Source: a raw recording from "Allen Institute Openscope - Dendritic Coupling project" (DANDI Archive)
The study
The collection was made to ask whether coupling between apical dendrites and cell bodies of pyramidal neurons depends on how well visual input matches predictions. Awake head-fixed mice, free to run on a wheel, were habituated to Gabor-patch sequences and natural movies, whose patterns were violated in later sessions.

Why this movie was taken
It is one excerpt of many recordings, not chosen for what it shows, and may be uneventful. Male mouse 644972 (Rbp4-Cre;Camk2a-tTA;Ai93, 160 days old), posteromedial visual area; GCaMP6f in layer 5 pyramidal neurons brightens when calcium rises. Two planes were recorded simultaneously by two-photon: left, nominal depth 19 µm, aimed at apical dendrites; right, 302 µm, aimed at cell bodies. A bright cell can ghost at the same spot in the other panel. Four 0.3 s Gabor images and a 0.3 s blank repeat every 1.5 s throughout; pattern-violating sequences at 7.9-10.6 s and 31.9-36.1 s. Recorded running speed is 0 throughout. Clip 0 to 50.12 s, 160 frames; recorded at 9.5 Hz, 3 raw frames averaged per frame (about 0.3 s), so faster changes are blurred. Motion-corrected and denoised by the authors; fixed contrast set separately per panel; panels shrunk; scale not recorded.

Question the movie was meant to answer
Does calcium signal in either plane change over time, where, and is any change related to the regular or pattern-violating sequences or between the planes?

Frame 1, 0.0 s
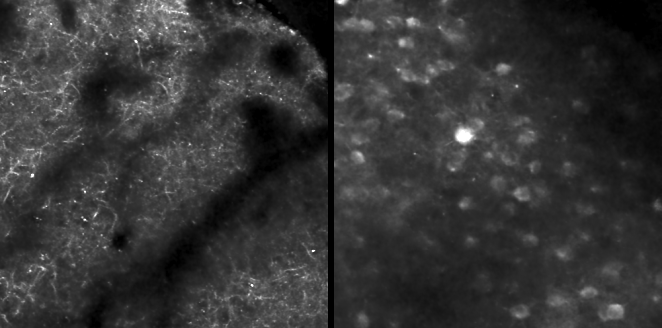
Layer 5 pyramidal neurons span the cortex. Their cell bodies lie deep and send spikes out of the area, while their apical dendrites climb to branch just under the pia. From other work, the tuft collects much of the feedback from higher areas and the basal dendrites receive more of the local and feedforward input. Back-propagating spikes and dendritic calcium spikes link the two compartments, and the experiment asks whether that link changes when a learned image sequence is violated.

In the superficial plane, fine GCaMP6f-filled processes with bright puncta form a dense mesh, consistent with tuft branches, though some could be axons. Broad dark bands and patches through it are probably surface blood vessels and their shadows. In the deep plane, scattered cell bodies glow dimly, several as rings around a darker nucleus, as expected for an indicator largely kept out of the nucleus. One cell is far brighter, enough to saturate; a faint disc at the same spot in the superficial plane is probably its ghost, not a dendrite.

That cell may be firing, or may have high resting calcium or strong expression; one frame cannot tell. Most others look close to baseline, in a mouse that is sitting still. Which tuft branch belongs to which cell body cannot be traced here.

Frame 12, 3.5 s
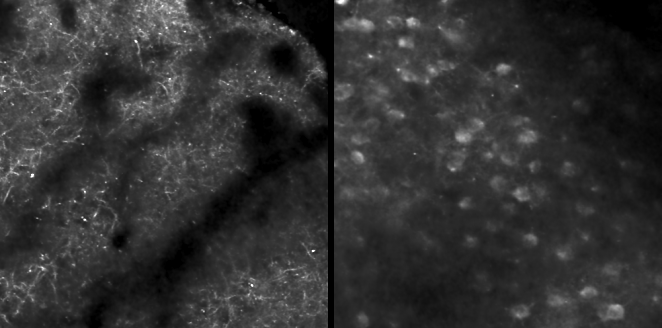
Individual layer 5 neurons are taking turns being active rather than firing together. The very bright cell fades steeply by 1.3 s and then more slowly to near its neighbours' level, so its earlier brightness was mostly a calcium transient, probably the tail of a spike burst being cleared by pumps and buffers. It remains moderately bright, perhaps from its resting calcium or expression.

Other cell bodies light up briefly: a few around 0.6 s, one dim cell near 1.9 s, and two separated cells at 2.8 s that have largely faded by 3.5 s. Such short transients fit a few spikes each. One cell near the plane's edge saturates at 0.6 s and rises again from 2.2 to 2.8 s, so the same neuron can fire repeatedly.

In the superficial plane, a few short branch segments flare at 0.6 s and are mostly back by 1.3 s. Two others then flare together, peaking at 1.6 s, and another lights at 2.8 s, while the rest of the mesh stays steady. No equally bright cell body sits at the same spots, which argues against ghosts. These flares could be local dendritic calcium events or back-propagating spikes; coincidence with cell-body activity does not show they share a neuron. Only the regular sequence is playing, and two cycles are too few to establish locking to it.

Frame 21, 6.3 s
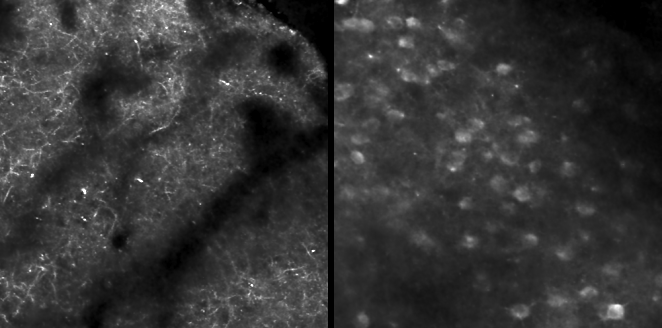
Layer 5 cells are still firing in brief, separate bursts, while tuft activity stays confined to small branches. At 4.4 s one cell body at the edge of the deep plane flares to saturation together with a short process leaving it. About half of its rise is left by 5.0 s and most is gone by 6.0 s, which fits a brief spike burst followed by calcium clearance. A round spot directly over it in the superficial plane is probably its ghost. A distant cell that was already moderately bright flares at 5.7 s and is still raised at 6.3 s, while most neighbours barely change.

In the superficial plane, a short segment lights up at 5.7 s, offset from the flaring cell but toward the same corner of the field, and fades as several scattered segments brighten at 6.3 s. These have dendritic shapes and do not overlie flaring cells, which argues against ghosts. The 5.7 s coincidence could reflect a back-propagating burst or two unrelated neurons. The 6.3 s segments come with a modest rise in one diffuse, probably out-of-focus deep cell and a slight brightening of the mesh in both planes, so they could belong to that cell or be driven locally. The regular sequence continues, and the different cells involved show no clear locking to it.

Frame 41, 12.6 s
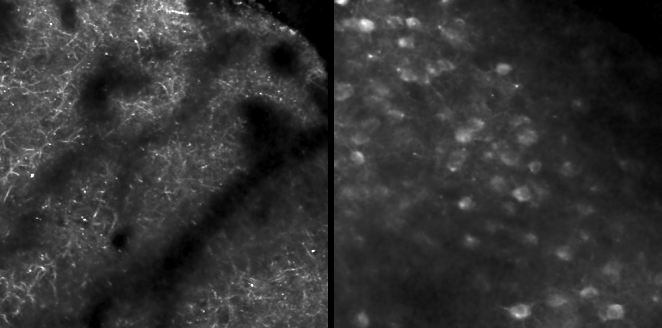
Layer 5 neurons reactivate in familiar soma-tuft combinations, and the broadest tuft event so far comes after the pattern violation, not during it. The scattered segments of 6.3 s peak at 6.6 s with the same diffuse deep cell, then fade. The cell that burst at 5.7 s has nearly recovered by 7.3 s, then bursts again at 7.9 s together with the same offset tuft segment. Repetition makes a shared neuron more likely. Two other cells flare with it, but all three begin to rise at 7.6 s, before the violating images at 7.9 s, so the violation did not trigger them.

During the violation (7.9-10.6 s), neighbouring tuft segments light up at 8.5 s. At 9.8 s a widely separated pair that flared together at 0.6 s flares again, a frame after a cell at the edge of the deep plane brightens. Nothing spreads across the population.

At 11.0-11.3 s, with regular images back, a long branch and two distant ones light up together and fade by 12 s. Their shared onset and decay suggest one tuft engaged by a dendritic calcium spike or back-propagating burst. Only a diffuse deep cell rises weakly with them, so the parent may lie out of focus. A central cell flares at 11.7 s and other tuft segments brighten at 12.6 s.

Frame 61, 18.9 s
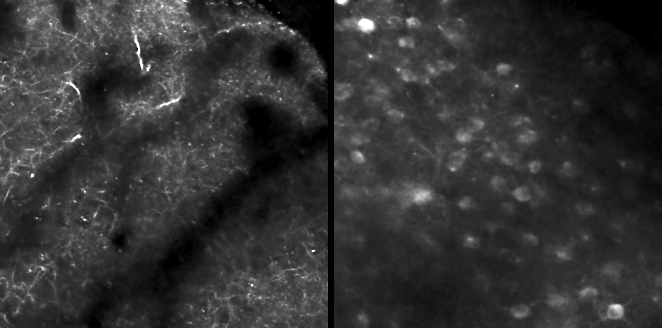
A broad tuft event begins at 18.6 s and is still bright at 18.9 s: several long, well-separated branch segments light up together after a quiet stretch. As at 11.3 s, that pattern suggests one neuron's tuft was engaged by a dendritic calcium spike or a back-propagating burst. Two of these branches also flared together at 1.6 s, which supports common ownership. A diffuse deep cell, probably out of focus, rises with them from 18.6 to 18.9 s and is the best candidate parent. A sharp, saturated cell flares at the same time, but it has fired repeatedly without these branches.

Other bursts engage the tuft unevenly. A segment seen at 0.6 s flares again at 14.2 s, both times with a rise in the same deep cell. A central cell and a thin adjoining process brighten at 15.4 s with two tuft segments, then recover by 16.1 s. The cell that burst at 5.7 and 7.9 s fires again at 15.4 and 18.3 s, yet its usual tuft segment does not respond at 15.4 s and barely responds at 18.3 s, so coupling in this candidate pair is variable.

A cell at the plane's edge flares at 14.5-14.8 s and clears over about 2.5 s. Only the regular sequence was playing, so broad tuft activity does not require a violation.

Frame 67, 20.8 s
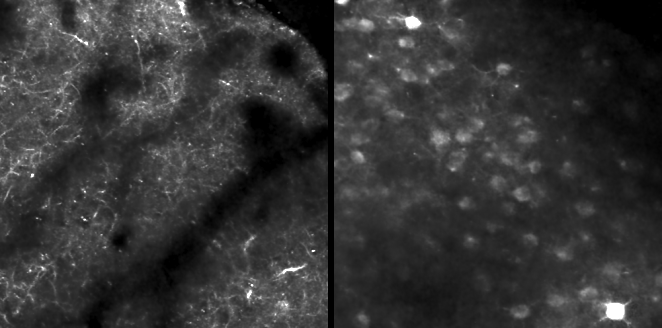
Layer 5 now shows its best candidates so far for joint tuft and cell-body activity, as regular images continue. The 18.6-18.9 s tuft event mostly fades by 19.5 s, and both deep cells lose most of their calcium rise by about 19.9 s, suggesting that this activity was not sustained.

At 20.5 s the cell that burst at 5.7 and 7.9 s flares to saturation, showing its basal dendrites, while three sharp tuft segments light up in its part of the field. All stay bright at 20.8 s. One of them also lit up with the two earlier bursts, so its pairing with this soma has now recurred three times; the other two did not join then. A somatic burst that invaded this cell's own tuft, or a dendritic calcium spike that drove it, would explain the shared onset; 0.3 s averaging hides which came first. The three segments are offset from the soma, but a fourth, rounder spot directly over it is probably its ghost.

A second cell also flares at 20.5 s, two tuft segments nearer to it brighten over the same frames, and a diffuse central cell brightens at 20.8 s. Because three somata are active together, some of the newly recruited branches may belong to either of the others.

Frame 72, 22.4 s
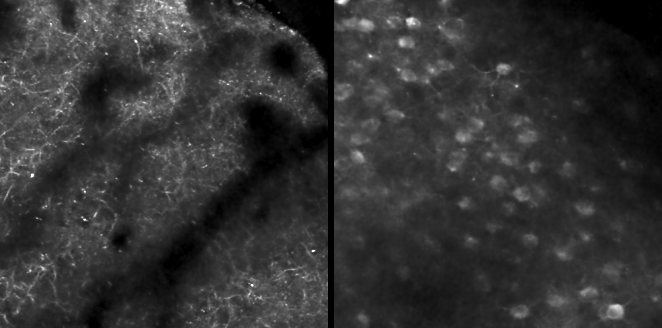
The paired event is ending, with calcium leaving the tuft sooner than the cell body. The three segments near the large bursting cell drop sharply by 21.1 s, while its soma is still saturated and declines over the next second, staying moderately bright at 22.4 s. Thin dendrites have more membrane per volume, so pumps probably clear them faster; continued somatic spiking without tuft invasion could also contribute, and saturation hides the soma's early decline. The difference therefore fits shared activation but does not prove one neuron. The second bursting cell also fades, and the two tuft segments lit beside it are largely gone by 21.4 s.

Another deep cell brightens at 21.4 s, peaks at 21.8 s and is near its starting level by 22.4 s. A small tuft segment far from it, and a cell at the opposite edge that has fired many times, brighten over the same frames. No broad tuft event accompanies them, so these cells probably fired a few spikes that did not strongly engage their tufts, or their tufts lie outside the plane. Regular images continue, and activity remains cell by cell.

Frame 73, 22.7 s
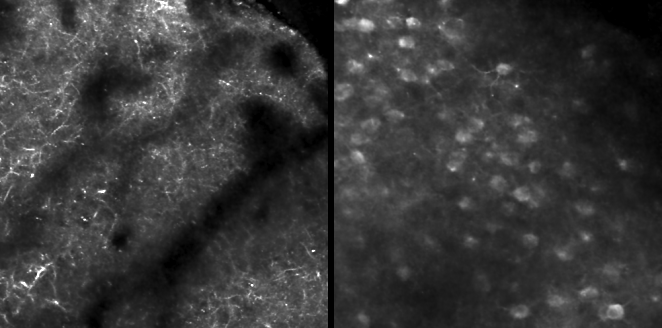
Layer 5 brightens diffusely in both planes at once, the largest field-wide rise in the clip so far, with a strong local tuft event on top of it. Within one averaged frame the dendritic mesh and the deep background gain about 12-15% over their usual level. Widespread weak activity in axons and dendrites, perhaps from a shared input or arousal shift, could do this; since both planes share the change, a brief shift in illumination or detection could also contribute.

Within that rise, a forked dendrite goes from dim to saturated, with a short segment beside it and another well away, across a dim band. Calcium fills a connected stretch including the fork rather than a single spot, which suggests a regenerative dendritic event or a back-propagating burst. The separate segments could belong to the same tuft or to other neurons.

No deep cell flares strongly. Several diffuse, probably out-of-focus somata rise moderately, including one close to the fork's lateral position, which is the best candidate parent. The parent may equally lie outside the deep plane, so this is not evidence of a tuft event without somatic spiking. The large cell that burst at 20.5 s does not rise again. Regular images are playing, so this broad tuft event, like those at 11.3 and 18.6 s, needs no violation.

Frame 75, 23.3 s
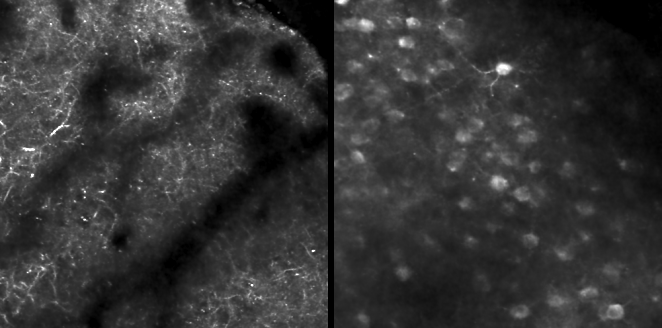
The field-wide surge and the forked dendrite fade together while new, more local activity begins. Both are still high at 23.0 s; by 23.3 s the fork is close to the surrounding mesh and most of the diffuse rise is gone, so that event was brief. The diffuse deep cell near the fork peaks at 23.0 s and clears more slowly, compatible with it being the fork's parent. Meanwhile a different elongated tuft segment lights up at 23.0 s, as a short one near it brightens further, and both remain bright at 23.3 s. The diffuse cell's slow decay matches these as well, so ownership stays open.

At 23.3 s two sharp deep neurons flare. One saturates and shows its proximal dendrites, with a fine beaded process beyond them that may be a distal basal branch or axon; the other, more central, brightens less. Both probably fired bursts, and calcium in the basal dendrites fits back-propagating spikes.

The new tuft segments rise a frame earlier and lie laterally far from both sharp somata, so different neurons seem likely. No new tuft segment clearly brightens with the somatic flares in this frame, so these bursts have either not yet invaded the tuft or did so outside the plane. Regular images continue.

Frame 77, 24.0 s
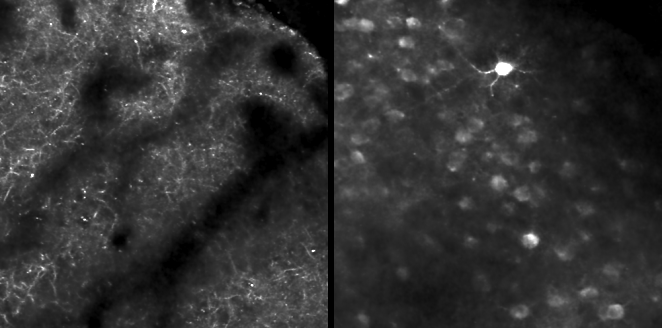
One deep neuron keeps firing, and a small part of the tuft now joins it. The bursting cell that shows its proximal dendrites grows brighter through 23.6 s, and its soma is fully saturated at 24.0 s. Its basal branches peak at 23.6 s and stay bright at 24.0 s, so the burst lasted longer than most here, though saturation hides whether somatic calcium is still rising. The fine beaded process does not brighten much beyond its 23.3 s level, so its ownership is uncertain.

In the superficial plane, short segments in the same part of the field, and one farther away, start to rise at 23.6 s and are bright at 24.0 s, a frame or more after the soma flared at 23.3 s. That order fits back-propagating spikes reaching parts of this cell's tuft as the burst continued, though another neuron could own them. A round spot directly over the saturated soma is probably its ghost and is not counted.

The central cell rises slightly more at 23.6 s and is falling by 24.0 s, when another neuron, which flared at 23.6 s, is still bright. Both tuft segments lit at 23.0 s drop sharply by 23.6 s. Strong somatic firing therefore goes with a limited tuft response in this plane. Regular images continue.

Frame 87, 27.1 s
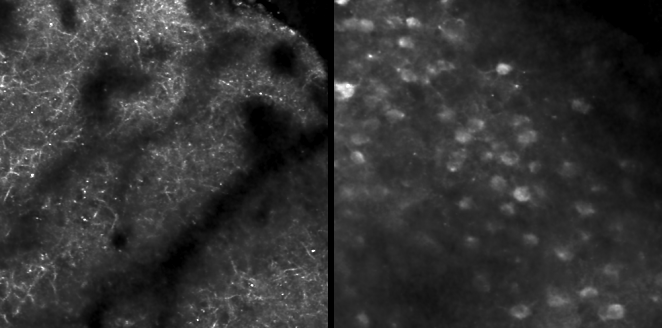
The long somatic burst is over, and calcium is leaving that neuron, first from its dendrites and then from its cell body. Its basal branches dim sharply by 24.6 s while the soma is still saturated; the soma then fades over about 2.5 s to a moderate level. The tuft segments that joined it are back near baseline by 24.6-24.9 s, also well before the soma. Thin dendrites probably clear calcium faster, as suggested for the tuft earlier. The fine beaded process fades with the basal branches, which favours the idea that it belongs to this cell.

One tuft segment far from this cell saturates at 24.6 s, stays bright at 24.9 s and is gone by 25.5 s. A deep cell at the plane's edge, almost a whole field away, saturates in the same frame and fades over the next second. That cell also flared at 0.6 s without this segment, so chance coincidence, a local dendritic event or an unseen parent is likelier than a shared neuron.

At 25.5 s a different deep neuron and a beaded process running from it light together, probably from back-propagating spikes, and largely recover within a second. At 15.4 s it had coincided with two tuft segments that stay quiet this time. At 27.1 s a cell at the plane's edge saturates and a central one brightens, without an obvious tuft event. Regular images continue.

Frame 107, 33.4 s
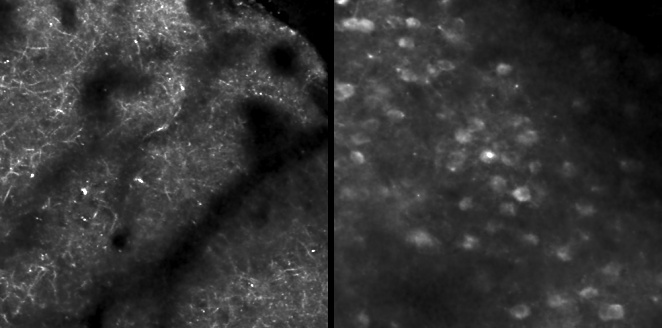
Layer 5 goes through a mostly quiet stretch, then becomes active in both compartments during the second pattern violation, which starts at 31.9 s. From 28.1 to 31.2 s activity is sparse: small groups of tuft segments brighten, notably at 28.7-29.3 s, one soma near the plane's edge saturates at 29.6 s with a short tuft segment, and another rises at 30.6 s. A cluster of neighbouring tuft segments flares at 31.5 s, before the violation begins.

At 32.5 s, two well-separated deep cells are saturated, one having started to rise at 32.2 s, while the tuft stays fairly quiet. By 33.4 s both are fading and a central cell has saturated. Several scattered tuft segments light up at 33.1-33.4 s, including a long stretch beside a vessel. Four of these segments are the same set that lit up at 6.3-6.6 s, and the same diffuse deep cell rises with them again. That diffuse cell is therefore a better candidate parent than the saturated central one.

The timing fits a response to the unexpected images, but this set had fired during regular images too. Broader tuft events at 18.6 and 22.7 s came with regular images, and the first violation evoked nothing this broad. Chance remains plausible.

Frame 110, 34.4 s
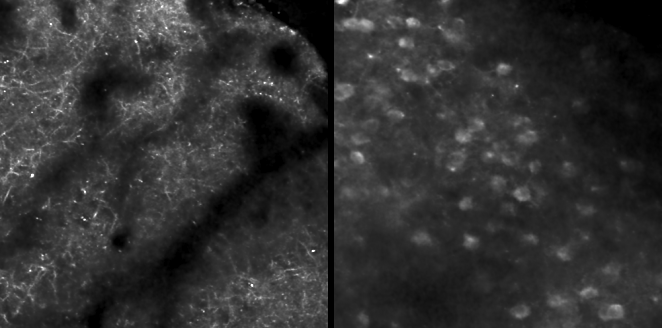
The joint flare-up dies away while the violating sequence is still playing, so neither compartment shows sustained activation. The recurring tuft segments lose roughly half of their rise by 33.7 s, the part beside the vessel included, and by 34.0 s nearly all have rejoined the surrounding mesh. Their shared decline, like their shared onset, supports one tuft.

The saturated central neuron loses most of its calcium rise over the same 0.6 s, as expected after a short burst that was not renewed. Its decline overlaps the tuft's, but it was silent when the same segments lit up at 6.3-6.6 s. The diffuse, probably out-of-focus cell that did accompany them then peaks at 33.7 s and fades more slowly. A soma clearing calcium later than its thin dendrites would behave this way, so it remains the likelier parent.

Other neurons keep their own timing. A nearby cell dims by 34.0 s and brightens again at 34.4 s, probably from renewed spiking, with no clear tuft partner. If the unexpected images contributed, their effect here was brief and limited to a few cells; the same decay would follow a chance coincidence.

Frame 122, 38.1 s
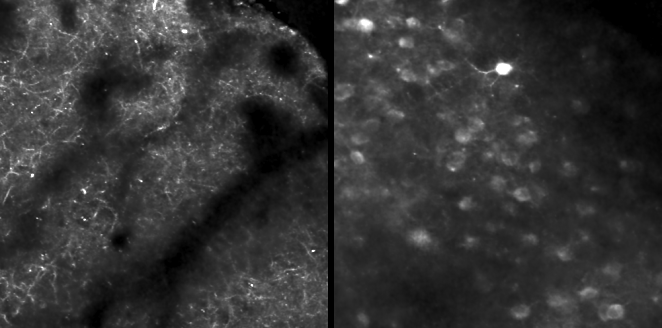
As the second violation ends at 36.1 s, layer 5 activity remains brief and cell by cell; the strongest event here comes only after regular images resume. One deep cell saturates at 34.7 s and is fading at 35.0 s as a short, laterally distant tuft segment starts to rise, peaking at 35.3 s; the delay makes them a weak pair. At 35.6 s three others brighten, one to saturation, as that segment dims. All are clearly weaker by 36.3 s, with no broad tuft event.

The neuron that fired the long burst at 24.0 s then builds up calcium: its soma and curved basal dendrite brighten modestly at 37.2-37.5 s, together with one of the tuft segments that joined it at 24.0 s. After a brief dip its soma saturates and the dendrites fill sharply at 38.1 s, and all three of those segments light up. This fits sparse spiking that escalates into a burst, and the repeated partnership makes it more likely that they are its own tuft, invaded weakly by weak firing and fully by the burst.

A second set of segments starts at 37.8 s and brightens at 38.1 s with the diffuse deep cell that accompanied it at 6.6 and 33.4 s. At least two soma-tuft partnerships are therefore active together.

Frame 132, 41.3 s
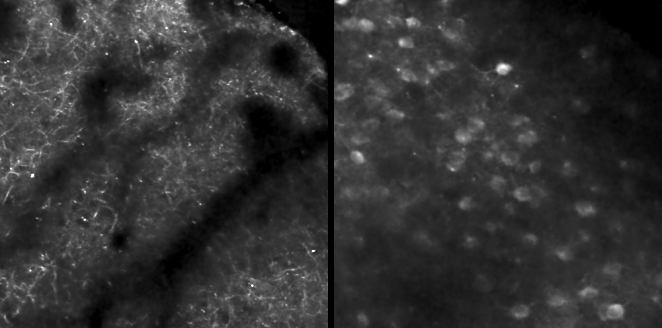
The strong burst at 38.1 s did not keep its tuft partners active for long: the superficial segments have mostly faded by 38.8 s while that soma is still saturated. The soma's calcium falls by 39.1 s, then rises again with its basal dendrite at 39.7 s, probably from renewed spiking. One of its partner segments brightens again with this renewal, to little more than half its earlier rise, and the others hardly respond. Graded, partial tuft invasion would explain this, and it keeps these segments as likely parts of the same cell. A round spot over the soma that also brightens is probably its ghost.

Another match follows at 40.3 s. A neuron at the edge of the deep plane saturates and shows a short process, while a long curved tuft branch and two separate segments light up. They lie toward the same edge but about a third of the field from the soma, which rules out ghosting and requires an oblique apical dendrite if they share a neuron. Both compartments are dimmer at 40.7 s and near baseline by 41.3 s. Shared onset and decay fit a back-propagating burst or dendritic calcium spike in one neuron, though continuity is untraced and averaging hides the order. Regular images are playing, so this candidate coupling again needs no violation.

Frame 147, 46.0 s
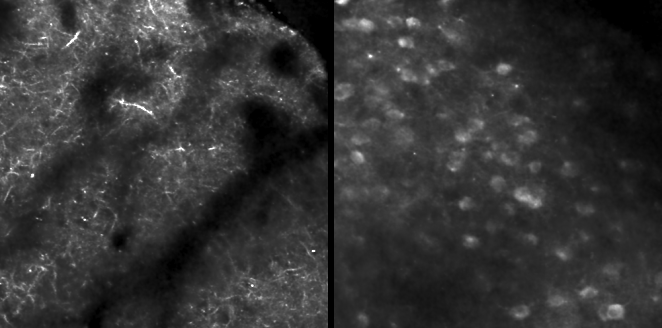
Layer 5 stays sparse for about four seconds, then produces another broad tuft event without a strong somatic burst in the deep plane. The cell that fired repeatedly clears its remaining calcium by about 43 s. Others then take brief turns: one flares at 43.2-43.5 s and two at 43.8 s. At 44.1 s the cell that burst at 5.7, 7.9 and 20.5 s saturates again, and two tuft segments that lit with it before light up in the same frame. Both segments are nearly gone by 44.8 s, before the soma, which makes this one of the best-supported soma-tuft partnerships here. Another cell and a separate short tuft segment, far from it laterally, brighten at 44.4 s.

At 46.0 s several well-separated tuft segments light up together. Among them are the long branch and two distant ones that formed the broad event at 11.3 s; the long branch and one companion had also brightened weakly at 43.2 s. Each time the same diffuse deep cell rises a little, so that cell, out of focus, is a plausible parent. The remaining segments were not part of the 11.3 s event. Two adjoining deep somata brighten moderately with them, which could mean that a second neuron is active too. Regular images continue, so broad tuft activation again needs no violation.

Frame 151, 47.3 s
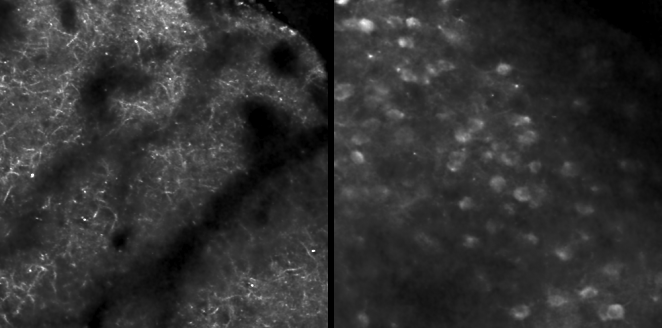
The broad tuft event now separates into two sets with different time courses, so it probably involved two neurons. The two short segments lying in line, plus others farther away, drop by 46.3 s. The long branch stays bright in that frame and an oblique segment well away from it brightens further; both fall steeply by 46.7 s and have nearly rejoined the mesh by 47.0 s. The slower set is the one that lit up by itself at 11.3 s, which supports its belonging to a separate tuft.

The deep cells also diverge in step. The two adjoining somata, laterally near the in-line segments, have already dimmed by 46.3 s, one ending near its surroundings and the other still moderately bright. A diffuse, probably out-of-focus cell, closer to the long branch, peaks at 46.3 s and then fades, as it rose with that branch before. Two soma-tuft pairings therefore fit better than one tuft whose branches clear calcium at different rates.

A small tuft segment brightens at 47.0 s and fades, then two separated somata brighten modestly at 47.3 s without a tuft match. Regular images continue.

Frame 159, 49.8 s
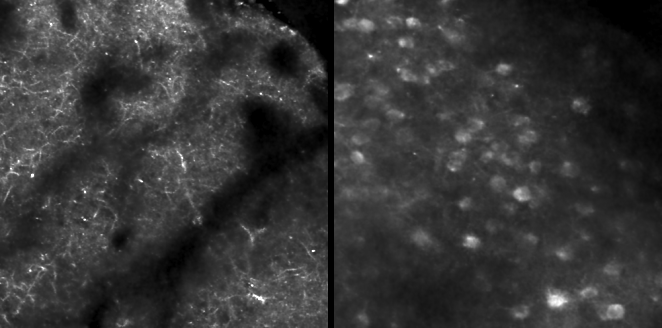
Layer 5 shifts abruptly from near silence to one of its broadest joint events in this clip, again during regular images. Through 49.5 s the tuft stays mostly quiet and only one soma brightens slightly, at 48.2 s. At 49.8 s, five separated deep somata rise within one averaged frame: one saturates, a second flares strongly, and a central, a diffuse and an outlying cell rise less. Both planes also brighten diffusely, by roughly 7-12%, as they did more strongly at 22.7 s. A shared input or a change in arousal could have recruited these cells; an illumination change could add to the diffuse part but would not pick out single somata, and chance is also possible.

In the same frame a long tuft branch, a forked one and a short saturated segment light up. The last two lie near the saturated soma laterally, a plausible pairing. The long branch lies nearest the central cell, but that cell burst at 11.7, 32.5 and 35.9 s without it, so the saturated soma may own this branch too. Their dendritic shapes argue against ghosts. The short segment had already brightened faintly at 49.5 s, before its candidate soma, which could mean local input came first, though one frame cannot establish cause.

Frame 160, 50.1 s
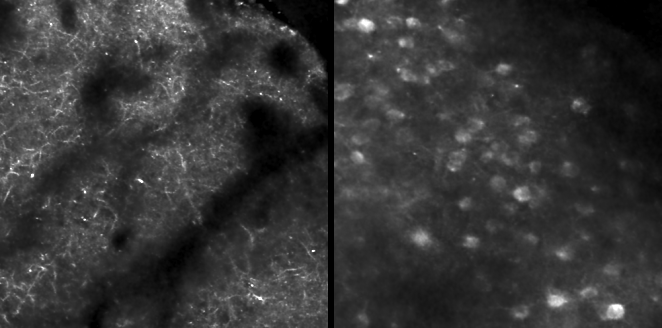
The joint event at 49.8 s breaks up as the clip ends: calcium leaves the tuft quickly while somatic activity passes to other cells. The long branch, the forked branch and the short segment all lose between a third and a half of their rise within one frame. The saturated soma and the second strong flare are fading too, but the central soma stays nearly as bright, which further weakens its pairing with the long branch.

The diffuse cell keeps rising, and a short tuft segment brightens sharply with it, two related segments more weakly. This is the set that accompanied the same cell at 6.6, 33.4 and 38.1 s, its fourth joint appearance. Two widely separated somata near opposite edges of the plane also brighten sharply, probably from new bursts. These staggered onsets favor overlapping bursts in several neurons over one synchronous volley, though the diffuse brightening of both planes persists, and a shared drive could recruit cells at different delays.

Regular images are playing. Across the clip, both compartments change briefly and sparsely. Several branch sets return with the same cell body, which supports real soma-tuft pairs although continuity is untraced, and none is consistently tied to violations.

